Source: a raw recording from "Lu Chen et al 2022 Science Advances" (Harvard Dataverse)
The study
Six head-fixed mice were each filmed with a miniscope and a behaviour camera in six sessions: air, heat or von Frey filament to the face, with full or no whiskers. Other mice had fibre photometry. The authors' code scores stimuli, whisking and wiping.

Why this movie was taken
It is one of many session recordings, not chosen for its content, and may be uneventful. Awake C57 mouse c2h6, whiskers intact, on a wheel; synapsin-GCaMP6f in layer 2/3 of barrel cortex around the C2 barrel. A halogen lamp heats the whisker pad; lamp on at frames 21-46 (121.5-126.6 s) and 121-146 (141.5-146.6 s). Large left panel: local dF/F, smoothed, broad background changes subtracted (brighter = more calcium; black = each pixel's 30th percentile, white = +5.2%); vessel outlines can come from motion or blood volume. Top right: raw fluorescence, half size. Bottom right: mouse, log contrast, nearly dark with lamp off; whisk cycles not resolved. 160 frames, 0.2 s each (mean of 4), 117.5-149.5 s of a 29-min recording. Brain panels rigidly motion-corrected. Camera sync approximate; sub-second lags unreliable. Pixel size unknown.

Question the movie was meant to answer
Does calcium activity in the field, or the mouse's visible behaviour, change around the heat periods, and if so where and when?

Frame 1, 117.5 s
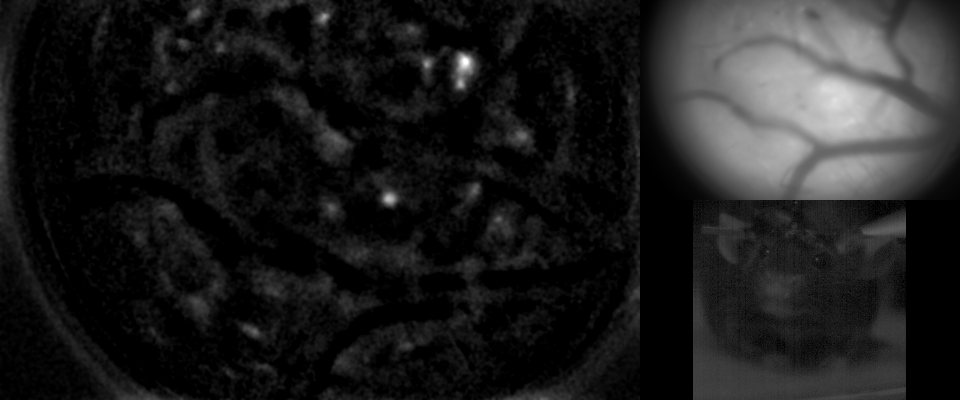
The neurons here are in layer 2/3 of barrel cortex, where touch on the whisker pad arrives through trigeminal afferents, brainstem, thalamus and layer 4. Synapsin-driven GCaMP6f reports calcium entering these neurons, mostly when they spike, so a brief burst should appear as a quick rise and a decay over about a second. Layer 2/3 is known from other work to fire sparsely, with few cells active at once. Lamp heat should instead recruit warm-sensing and, if hot enough, nociceptive trigeminal endings in the skin. The experiment asks whether that drive, or the whisking and face wiping it may provoke, reaches this patch of cortex.

Four seconds before the lamp, the cortex is already active at a low, patchy level. A tight pair of compact spots between the upper vessels and a single one nearer the middle stand out, probably individual neurons or small groups with elevated calcium, while most tissue sits near its own baseline. In raw fluorescence the branching surface vessels are dark because blood absorbs light and carries no indicator; in dF/F their darkness only means that they have not risen above their own baseline. The mouse faces the camera in near darkness, both eyes catching light, with no paw at its face; one frame cannot show whether it is whisking or running.

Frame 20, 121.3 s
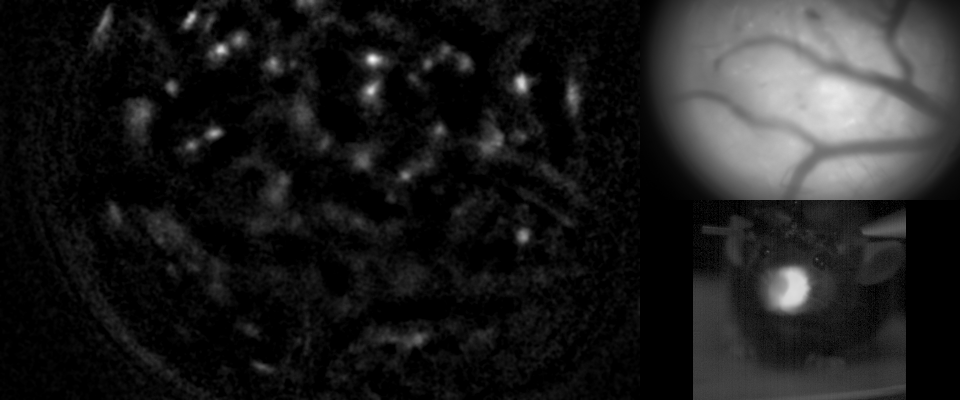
Layer 2/3 becomes more active before the heat arrives, so this rise cannot be a response to the lamp. The single spot near the middle peaks near 117.9 s and has lost most of its signal by 119.5 s, which fits a brief spike burst followed by GCaMP6f decay. A cell near the upper left rises from 118.5 s, peaks at 119.1 s and then fades; others follow, mainly around the upper vessels, and the number of bright compact spots more than doubles, from about 8 at 118.3 s to about 20 by 120.5 s. Raw fluorescence also climbs across the whole field by about 7% between 118.3 and 119.1 s, probably neuropil and out-of-focus cells; dF/F hides this because broad changes are subtracted.

The mouse is stepping over the same period. Its limbs and body start moving by 117.9 s, a forepaw lifts at 118.9 s, and movement continues to about 120.7 s, while its head stays fixed. Running-related input or arousal is therefore a likely drive: in other work about a third of layer 2/3 barrel cortex neurons became more active at running onset (PMC6565743). Streaks along vessels more likely reflect brain motion or blood volume.

By 121.3 s lamp light falls on the snout, with no wipe. One spot near the lower right vessel is brightening, but it was already visible at 120.7 s, and skin needs time to warm.

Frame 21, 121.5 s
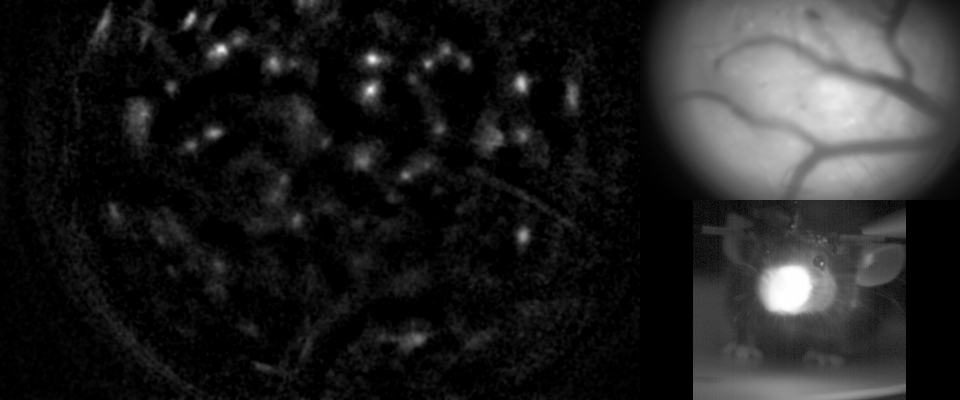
The lamp now lights the whisker pad brightly, but layer 2/3 shows no clear response to it yet. The neurons that were active at 121.3 s, mainly around the upper vessels, are still bright in the same places, and the spot near the lower right vessel persists without growing. A faint spot near the middle is too small a change to separate from ongoing turnover. A thin streak along the upper right vessel has strengthened slightly, which suggests a small brain shift or blood-volume change rather than neuronal firing.

This lack of change is expected: skin must absorb the light and warm before its thermosensitive trigeminal endings fire, and at threshold that probably takes longer than one 0.2 s frame. The light also reveals what darkness hid: spread whiskers, and both forepaws low at the wheel, away from the face. The ear facing us holds its position, so there is no visible startle or wipe at lamp onset.

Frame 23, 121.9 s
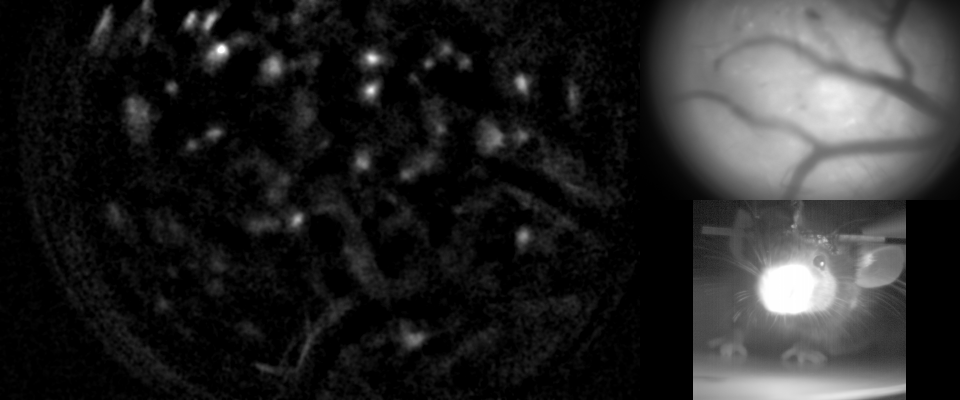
The mouse shifts its posture as the lamp brightens, but layer 2/3 shows no clear heat response. Between 121.5 and 121.7 s both forepaws slide to the same side, one ending beneath the snout, and they stay low at the wheel through 121.9 s. The eye facing us stays open and no paw reaches the face. This is probably a postural adjustment or the wheel rolling under its feet; the mouse was already stepping before the lamp, so nothing marks this small movement as a reaction to light or warmth.

In the cortex, most of the same neurons stay active around the upper vessels. A second spot appears beside one at the top edge at 121.7 s and persists, while one near the middle brightens modestly and a diffuse patch above it fades. This looks like continuing turnover, not recruitment. New bands hugging the vessels suggest brain displacement accompanying the movement, or blood-volume change. Lamp output is still rising, so the skin has received little heat.

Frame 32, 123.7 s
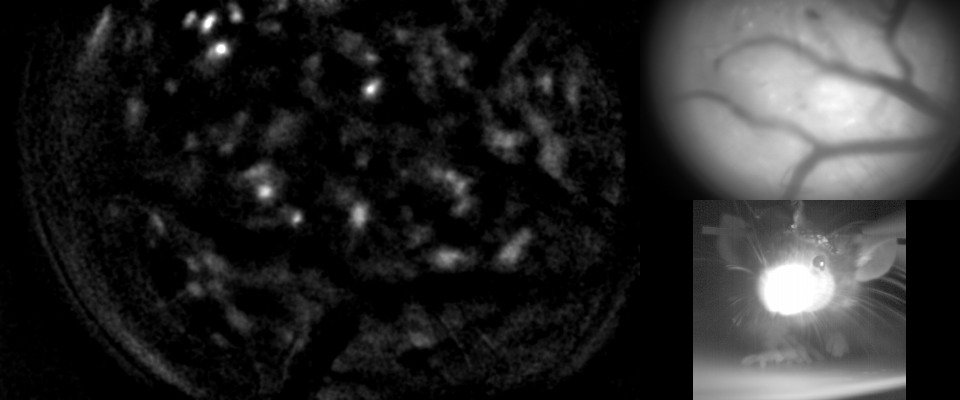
Layer 2/3 becomes more active across the field about 1 to 1.5 s after lamp onset, just as the mouse breaks into vigorous stepping. From 122.7 to 123.1 s, compact spots brighten across the tissue between the two main vessel systems, with broader patches beside the lower right vessel; most stay bright through 123.7 s. Meanwhile one cell of the tight upper pair and several others near the upper vessels fade, while its partner stays bright. The active set therefore changes, and more cells are active overall. Raw fluorescence also rises by about 5% across the whole field between 122.5 and 123.7 s, probably including neuropil and out-of-focus cells; dF/F cannot show this because broad changes are subtracted.

The mouse pauses near 122.1 s, then lifts its forepaws from 122.5 s and swings them alternately low over the wheel, and the ear facing us turns by 123.7 s. Neither paw reaches the face, so this is stepping, not wiping. Warming skin could be driving the cortex, the movement or both, but a field-wide rise also accompanied stepping before the lamp, so running and arousal explain this one without heat. Vessel edges may also shift with the brain, so the compact, lasting spots are better evidence of firing.

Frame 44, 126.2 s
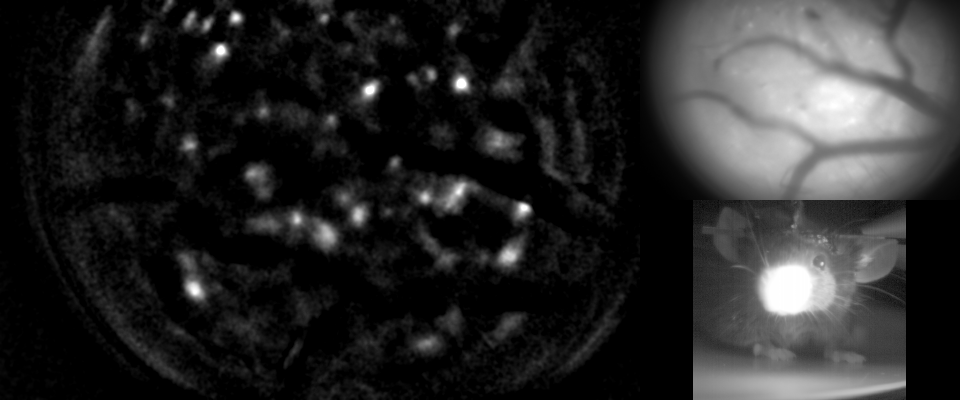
Layer 2/3 keeps recruiting neurons as heating continues, and each follows its own time course. A cell between the two main vessel systems rises from about 123.9 s, peaks near 124.9 s and has largely faded by 126.2 s, as a short spike burst would. Another, near the upper right vessel, brightens over the same rise but stays bright, probably because it keeps firing. Cells beside the lower vessels join later, while part of the cluster at the top edge weakens.

The forepaws finish stepping by about 124.5–124.9 s and then rest apart on the wheel, with no wipe; by 125.8–126.0 s even the whiskers are nearly still. Raw fluorescence stays at its plateau meanwhile, and new cells still appear, so ongoing limb movement is not required. Accumulated warmth becomes more plausible, but a running-related state can outlast the steps, and spontaneous turnover also remains possible.

Both vessel systems look darker from 124.5 s. With the tissue around them brighter, background subtraction alone could produce this, and movement-related dilation or a small focus change could add to it. The broad patch ending sharply at a vessel may therefore be partly non-neuronal. By 126.2 s the lit snout area shrinks because the lamp is starting to dim.

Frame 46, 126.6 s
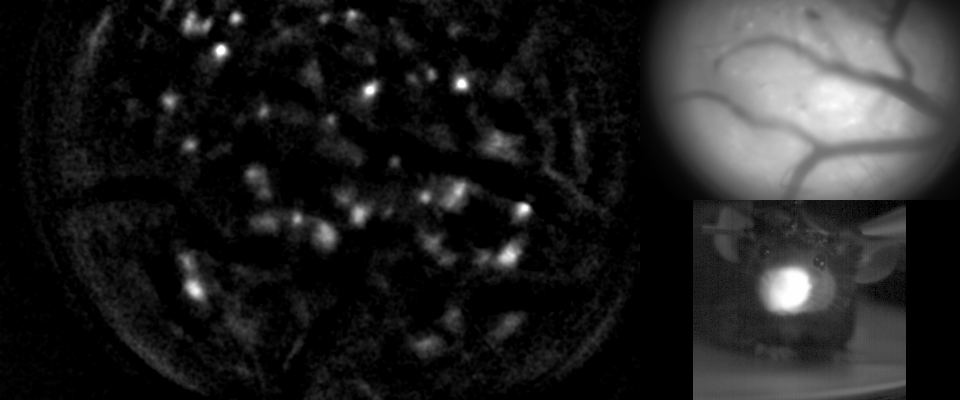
Layer 2/3 stays active as the lamp goes down, with no abrupt change in the cortex. Most neurons between the vessel systems and beside the lower right vessel remain bright, although a few of the lower patches weaken slightly. One cell left of the upper vessels rises steadily from barely visible to a clear spot, and parts of the top-edge cluster brighten, so individual neurons are still being recruited as light falls. Raw fluorescence across the field slips by about 2%, too little to call an off-response. This persistence fits the biology, because warmed skin cools more slowly than a lamp fades and GCaMP6f adds its own decay. It cannot separate lingering heat drive from arousal or ongoing turnover.

The mouse's eye, ears and visible forepaws hold position, with no wipe. Its whiskers vanish because illumination is lost, so they say nothing about whisking.

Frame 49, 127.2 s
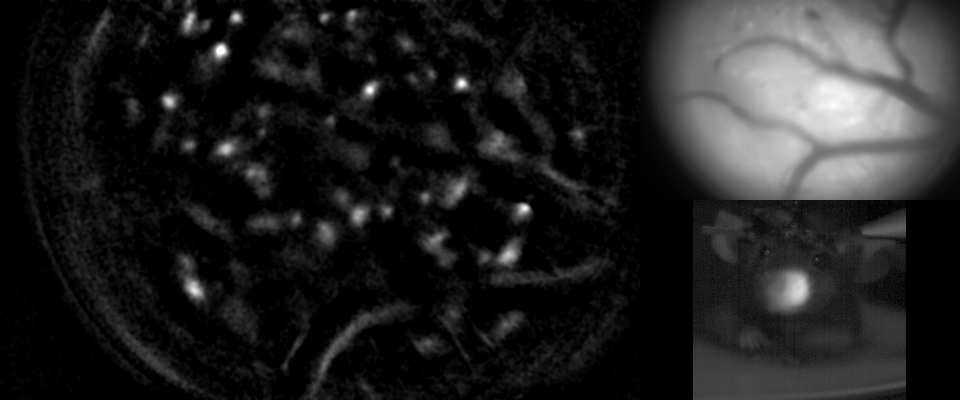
The mouse begins moving its limbs again as the lamp dims, while most active layer 2/3 neurons simply keep their calcium high. Its forepaws, still apart and low on the wheel at 126.6 s, blur out of view by 127.0 s. One reappears at 127.2 s, raised slightly above the wheel with digits spread, well below the face. This is probably a step, not a face wipe. Residual warmth could prompt it, but so could light offset or spontaneous movement, since the mouse was also stepping before the lamp came on.

One cell left of the middle, barely detectable at 126.6 s, appears at 127.0 s and strengthens by 127.2 s, consistent with new spiking. Its left-hand neighbour keeps brightening, while one cell above the lower vessel weakens. Turnover thus continues without a field-wide offset response.

Bright bands appear along both vessel systems at 127.0 s, as the paws move and the brain image shifts slightly sideways. Such abrupt, vessel-shaped changes suggest brain displacement more than firing, so the new diffuse patches near the upper vessels are weak evidence of recruitment.

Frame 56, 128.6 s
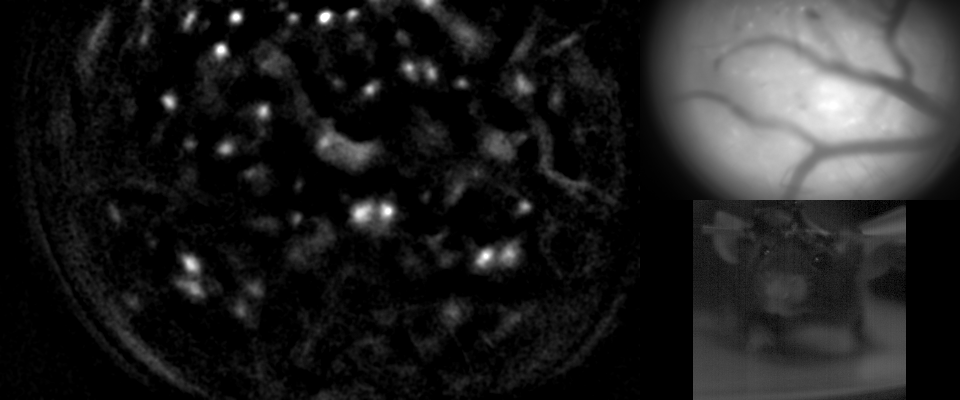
Layer 2/3 keeps changing which neurons are active as the lamp glow fades, with no field-wide switch-off. Just above the lower vessel, one cell brightens from 127.2 to 128.0 s to nearly match its already active neighbour, and both hold their calcium through 128.6 s, probably by repeated spiking. A cell near the lower right vessel rises similarly, and a close pair among the upper vessels brightens last, at 128.4–128.6 s. Meanwhile, two cells near the upper vessels and several lower right ones decline. Because new cells rise after light has fallen, slow GCaMP6f decay cannot explain all the activity. Cooling skin, movement and spontaneous firing remain possible drives.

The mouse keeps stepping through this whole interval: its forepaws blur and reappear low at the wheel and its body moves behind them, with the snout uncovered, so it is not wiping. Running-related drive is thus again available to the cortex without the lamp. The lower-vessel bands vanish by 128.2 s, as the sideways shift of the brain image reverses, while others appear along the upper right branch, supporting brain displacement. The broad central patch arising at 128.0 s could be neuropil activity, but that displacement makes it ambiguous.

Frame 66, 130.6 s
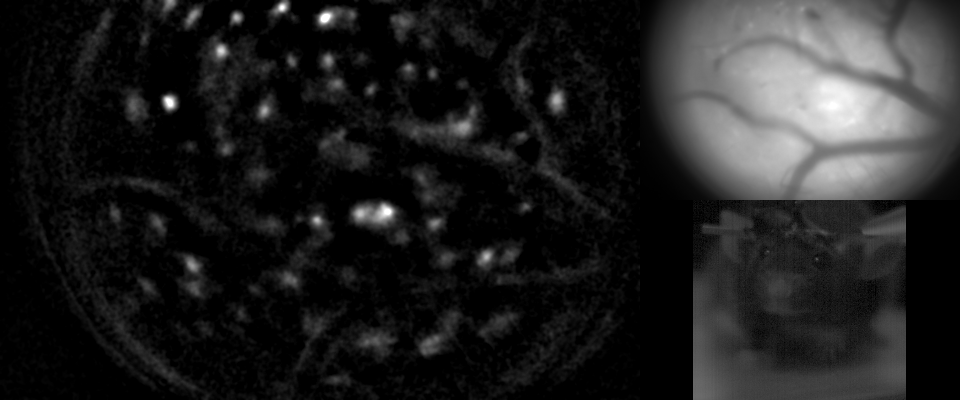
Layer 2/3 passes from one set of active neurons to another rather than falling silent, even though the lamp has been off for about four seconds. Bright compact spots are in fact most numerous near 129 s, about 2.5 s after the lamp (roughly 38, against 23 at lamp onset). The close pair among the upper vessels peaks at 129.0 s and fades over the next 1.5 s, as brief spiking followed by GCaMP6f clearance would. The lower right pair also weakens, while the pair above the lower vessel stays bright, so those cells probably keep firing. A cell to the left brightens by 129.6 s and holds, and another beyond the upper right vessel rises late. Staggered turnover like this also occurred before the lamp, weakening the case for a heat-locked response, although residual warmth remains possible.

The broad central patch decays gradually after 129.2 s, which fits neuropil activity but could still be partly displacement. The new streak and bright patch along the upper right vessel, and diffuse patches below the lower vessel, are similarly ambiguous.

The mouse is still stepping: its forepaws come and go low at the wheel and its body moves behind them, with no wipe. Activity is therefore at its height during movement, not during the heat itself.

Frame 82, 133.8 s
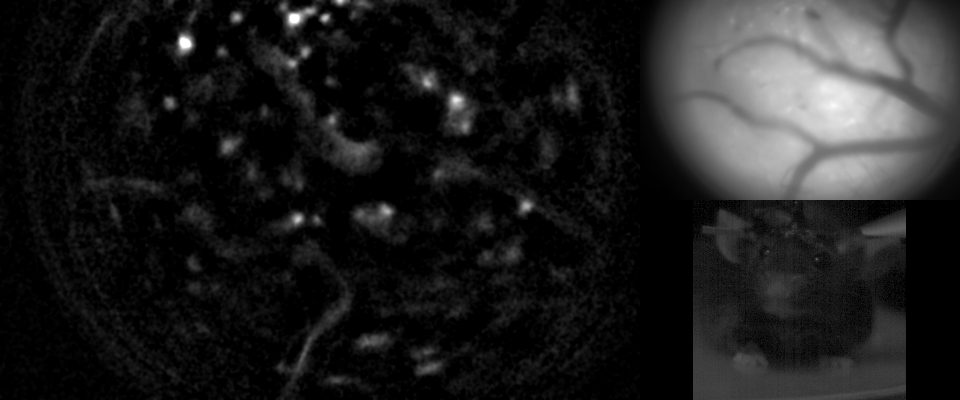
Layer 2/3 keeps exchanging one active set for another seven seconds after the lamp, which strengthens the case for ongoing turnover over a heat-locked response. The pair above the lower vessel, long sustained, declines from about 132.2 s, so its firing has probably slowed. The bright cell at the left also dims gradually. Others take over: a cell near the upper left is faint at 131.6 s and very bright from 132.6 s, top-edge neighbours follow by 133.2 s, and a cell just above an active one near the upper right vessel peaks latest. Such strong firing without the lamp shows how large spontaneous or movement-related events can be here.

The mouse steps until about 132.8 s, then plants both forepaws low on the wheel by 133.2 s and holds still, with no wipe. The number of bright cells starts to fall over the same seconds, as it would if running or arousal had been supporting them.

A curved diffuse band crosses from the upper vessels toward the middle between 133.2 and 133.8 s. It could be spreading neuropil activity, but deep blood-volume change or brain displacement is as likely, and the lower-vessel streak fades and returns meanwhile.

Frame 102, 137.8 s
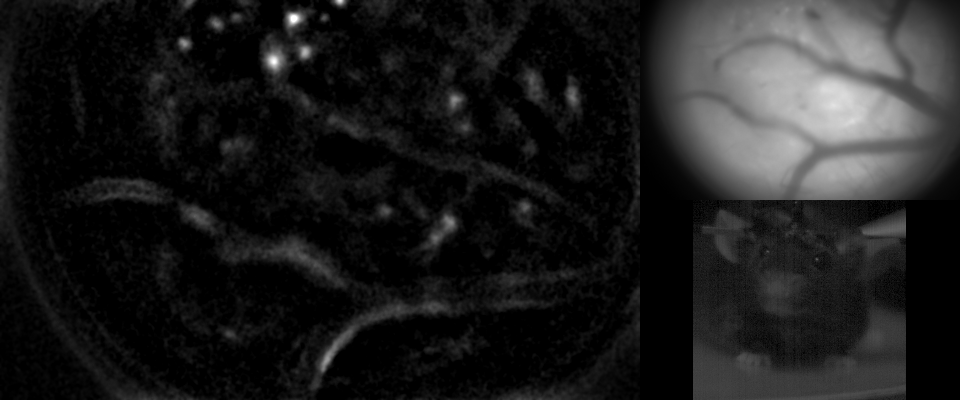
Layer 2/3 quietens across the field about 7 to 11 s after the lamp, and soon after the mouse stops stepping. Raw fluorescence falls by about 9% between 134.2 and 136.6 s, back to its level before the stepping began, and bright compact spots drop from about 22 to 8, consistent with reduced spiking and calcium clearance. The pair above the lower vessel nearly disappears by 136.4 s, its brighter neighbour fading more slowly. The bright upper-left cell and those near the upper right vessel also dim, while top-edge cells persist. New activity then appears: an elongated patch right of the middle at 137.2 s, and a cell among the upper vessels that becomes very bright by 137.8 s.

The mouse keeps its forepaws low and nearly still, with only a slight body and ear shift by 137.8 s and no wipe. Because the fall follows the end of stepping by about a second but the end of heat by about eight, loss of running-related drive or arousal explains it better than cooling skin.

The curved band collapses between 134.4 and 135.2 s as bands strengthen along both vessel systems, and the field margin later brightens too. Dimming tissue makes vessels stand out once broad changes are subtracted; brain displacement or vessel constriction may add to this.

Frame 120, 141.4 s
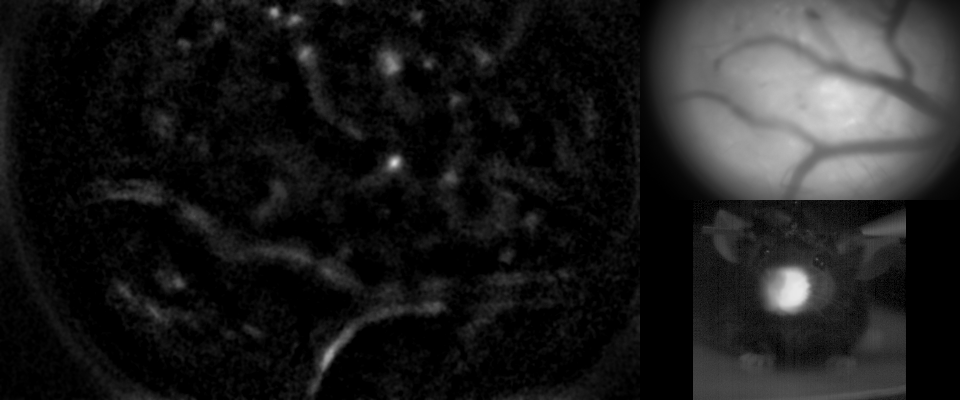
Layer 2/3 keeps handing activity from one set of neurons to another before the second heat period, so this turnover needs no fresh heat. The very bright cell among the upper vessels loses most of its signal by 139.0 s, consistent with a brief spike burst and GCaMP6f decay. Another cell farther right appears at 138.4 s, peaks near 139.0 s and then declines, while the elongated patch right of the middle fades. A compact cell near the middle appears by 140.8 s and is brighter at 141.4 s; it began rising while the snout was still unlit, so lamp heat cannot have started it.

The mouse's forepaws stay nearly still and low, though its body behind the head shifts slightly. This turnover therefore does not require stepping, but whisking or arousal could contribute. Bands along the upper vessel change shape and more probably reflect displacement or blood volume.

By 141.4 s the lamp lights the snout again, with no wipe; the skin has had little time to warm.

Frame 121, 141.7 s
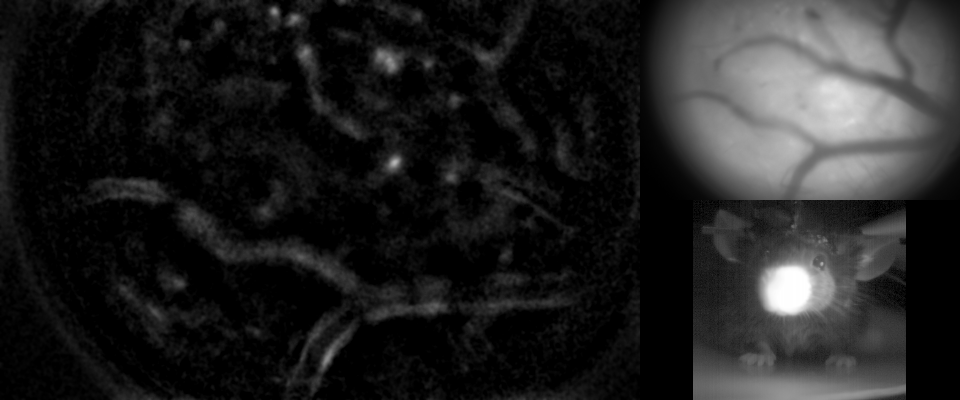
Layer 2/3 shows no new recruitment as the second heat period begins. The compact cell near the middle is slightly dimmer than at 141.4 s, consistent with calcium starting to clear, while the top-edge cells and those among the upper vessels stay active in the same places. As at the first onset, the skin has had only a fraction of a second to warm, so little thermal drive is expected yet.

Both vessel systems brighten abruptly, across much of the lower vessel's width and along several of its edges. Simple sideways displacement should brighten one edge and darken the other, so a small focus shift or vessel constriction is more plausible. Stray lamp light is unlikely, because the dark margin outside the field does not brighten with the lamp. None of these implies firing.

The mouse keeps both forepaws planted low on the wheel and its eye open, with no startle or wipe. Its spread whiskers appear because the lamp now lights them, so they do not show that whisking began.

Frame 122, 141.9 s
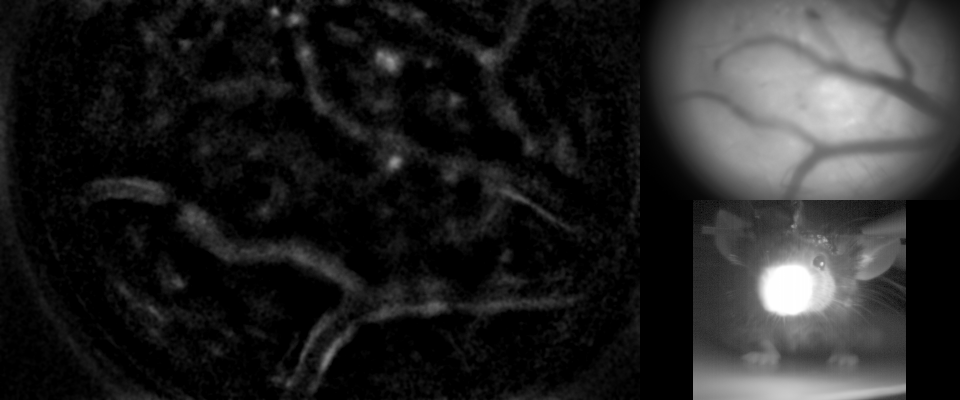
Layer 2/3 still shows no recruitment by heat: its active neurons hold their places or fade as the lamp brightens. The compact cell near the middle loses more signal, continuing its decline since 141.4 s, as calcium clearance after a brief burst would. The bright cell among the upper vessels also weakens, and no clear new compact spot appears. The skin has probably not yet warmed enough to drive its thermosensitive endings strongly.

The bands filling the lower vessel strengthen slightly, while those along the upper vessel and its right branch become clearly stronger and more continuous. The raw brain image softens at the same moment and the dark margin outside the field does not brighten, so a focus shift is likelier than stray lamp light; vessel constriction remains possible.

The mouse's forepaws shift very slightly and blur, probably as it adjusts its grip or the wheel rolls, but stay low and away from the face. More whiskers are visible in the stronger light, so whisking cannot be judged.

